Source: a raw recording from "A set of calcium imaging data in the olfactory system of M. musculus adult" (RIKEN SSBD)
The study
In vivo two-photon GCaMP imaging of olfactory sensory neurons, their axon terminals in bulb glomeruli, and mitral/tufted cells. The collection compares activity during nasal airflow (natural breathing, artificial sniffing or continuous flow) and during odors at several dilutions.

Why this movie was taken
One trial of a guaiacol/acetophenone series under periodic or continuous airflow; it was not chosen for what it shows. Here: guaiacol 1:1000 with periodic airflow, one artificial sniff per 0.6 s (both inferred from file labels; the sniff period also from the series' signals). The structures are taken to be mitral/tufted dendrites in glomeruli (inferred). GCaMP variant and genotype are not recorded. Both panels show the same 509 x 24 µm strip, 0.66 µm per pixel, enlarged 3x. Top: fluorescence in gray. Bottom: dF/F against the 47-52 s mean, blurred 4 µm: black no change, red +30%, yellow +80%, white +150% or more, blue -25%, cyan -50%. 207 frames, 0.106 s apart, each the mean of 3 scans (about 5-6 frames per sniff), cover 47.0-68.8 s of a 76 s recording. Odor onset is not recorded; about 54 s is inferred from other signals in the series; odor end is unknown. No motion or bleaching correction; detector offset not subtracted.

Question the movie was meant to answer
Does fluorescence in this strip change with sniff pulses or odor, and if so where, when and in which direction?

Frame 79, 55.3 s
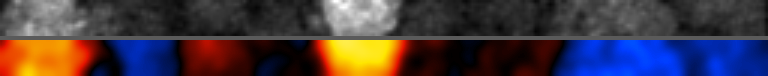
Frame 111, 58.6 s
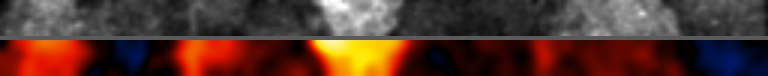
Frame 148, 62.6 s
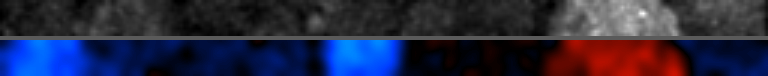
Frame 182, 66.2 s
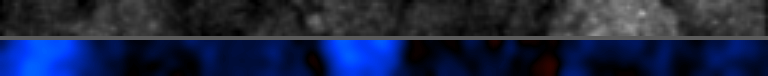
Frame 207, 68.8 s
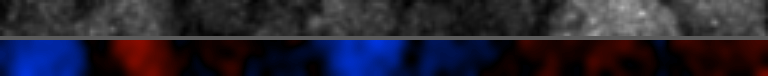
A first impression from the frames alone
The strongest odor responders drop straight below airflow baseline within about one sniff and stay there for about 8 s. Seen: in the kymograph the mid-strip tuft goes from its last pulse to below its airflow average within about 0.3-0.4 s. It deepens over roughly the next second and stays low to the end, while neighbours keep pulsing. There is no plateau at baseline and no normal first airflow pulse. Inference: the lost drive was probably already in place during the odor and only unmasked when guaiacol left, as expected for desensitised sensory neurons or depressed terminals. The loss covers tonic fluorescence as well as the sniff swing, so these tufts must normally carry standing activity. Prolonged local inhibition, for example GABA-B, would look similar.

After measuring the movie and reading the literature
Strongly smell-driven bulb units often go silent after odor
In one imaged strip of one mouse bulb, patches of smell-relay dendrites strongly excited by an odor usually fell below their ordinary airflow-driven level once it ended and stayed low for several seconds, while patches the odor had not excited mostly did not; why this happens was not tested.

What cannot be tested comes first. There is no sensory-axon signal, drug, blank trial or second animal, so the cause of this silence is open. My one attempt to see whether drive was already lost between guaiacol pulses was inconclusive.

What is seen is robust. Mitral/tufted glomeruli in this strip pulse with each artificial sniff. When guaiacol ends, the outer tuft (A) and mid-strip tuft (E) fall below their airflow mean 0.4-0.5 s after the last peak and below their usual between-sniff minimum by 0.5-0.6 s. The sniff rhythm almost vanishes, 0.003 against 0.034 in A. A neighbouring landmark and unresponsive domain F are unchanged, and domains B and G pulse at the next sniff. Both tufts remain clearly low for over 7 s, but not constantly: 29-39% of the drop is regained near 68 s.

Across six movies, 28 of 32 excited domain-trials undershoot, against 2 of 16 unexcited ones; 26 of 32 are low for at least 6 s. These are eight domains repeated over trials of one field. Excitation alone does not decide it. Guaiacol excites C about threefold, yet C dips for only about a second, and G recovers quickly after periodic acetophenone.

With acetophenone, A and E sink below their airflow level while odor is still on and barely recover, so loss of drive can precede offset. But B and D keep large pulses to the end of acetophenone and still go silent for 6-8 s, in 8 of 8 domain-trials. Collapse during odor is therefore not required. In continuous flow, steady fluorescence also falls, in 12 of 12 excited domain-trials, which supports standing activity.

I judge sensory adaptation or terminal depression about 50% likely as the main cause, and inhibition or intrinsic mitral/tufted changes about 40% (inference). Averaging, blur and display scaling cannot generate a domain-confined drop of seconds, though they blur its timing; acetophenone depths include some surround dimming.

Moss et al. 2026 (PMC13066794) already report suppression of odor-excited glomeruli after offset in such dendrites. What remains is the sub-sniff timing, the loss of the airflow swing, and a lead from one domain: G regains pulses under sniffs (2 of 2) but not under continuous flow (2 of 2), confounded by its stronger odor response there. The likely source paper could not be read.

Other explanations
1. Prolonged inhibition within the glomerulus (GABA-B, dopamine, periglomerular) or mitral/tufted afterhyperpolarisation or threshold change. About 40% as main cause. For: same confinement; B and D go silent straight after vigorous pulses; Moss et al. favour circuit or intrinsic mechanisms. Against: A and E stay at floor over 8 s after acetophenone, long for typical GABA-B (inference, not exclusion).
2. Residual odor blocking or inhibiting receptors, or a local airflow effect. About 5%. Whole-strip airflow failure is excluded in the guaiacol trials because B and G pulse on schedule.
3. Depolarisation block. About 3%: guaiacol never stopped the pulses, and block would be expected to hold calcium up.
4. Focus shift, bleaching, display or averaging. Under 2% for guaiacol A and E. In acetophenone trials unresponsive F and the landmark also fall to 0.76-0.88, so part of the depth there may be neuropil, out-of-focus light or optical change.
5. Lateral inhibition from neighbours as sole cause: unlikely, since B and H are reduced during guaiacol and released after it, the opposite timing.

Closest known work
Nearest opened: PMC13066794 (Moss et al. 2026, iScience). Two-photon GCaMP6f of mouse mitral/tufted glomerular dendrites, acetophenone among the odors. It reports suppression of odor-excited glomeruli after offset and activation of odor-suppressed ones, lasting seconds. Same: the core effect. Left as new here: sub-sniff timing of the fall, loss of the airflow-locked swing under controlled sniffs, and comparison with continuous flow; I saw none of these in the passages read.

Others opened:
- PMC4585128: 30 s odor reduces later odor responses for minutes, attributed to reduced peripheral input; tests odor responses, not airflow baseline.
- PMC8059884: suppressed M/T responses often co-occur with glutamate below baseline; window ends 0.5 s after offset.
- PMC13116878: basal glomerular activity partly from endogenous and airflow-evoked sensory spiking.
- PMC3610170: habituating sniff-by-sniff M/T responses.
- PMC4672005, PMC7335155: returned passages do not report this.
- PMC3761593 (Patterson et al. 2013, odor afterimage): not in the open collection, so not opened.

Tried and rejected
- Deconvolution of between-pulse drive: sign depends on assumed tau (A trough 0.091, 0.027, -0.038 for 0.2, 0.3, 0.4 s versus base 0.063, 0.048, 0.031). Not used.
- 'Only domains that collapse during odor go silent': rejected by B and D under acetophenone. My earlier wording that C collapsed below baseline was wrong: its mean fell to about baseline (0.91-1.03) with small pulses.
- 'Depth follows excitation': too simple (C under guaiacol, G periodic, D dips only about -0.15 despite +0.7 in dF/F).
- Some exponential fits failed; a registration call failed and was replaced by profile shifts: up to 0.75 display px in guaiacol and 1.5 in acetophenone trials for x 690-760; the low-contrast F segment gave up to 4 px during odor and is unreliable.
- Saturation 0.05-0.07% and no duplicate frames. Black clipping at most 0.3% in A and E, but 2-4% in C under acetophenone, which slightly limits C's depth there.
- Processing: averaging 3 scans and blurring 4 µm cannot create a multi-second, domain-confined drop, but smear crossing times by about 0.1 s or more. The baseline-referenced colour scale sets apparent depth; the drop is also in gray. The excerpt ends at 68.8 s, so full duration and recovery are unknown.

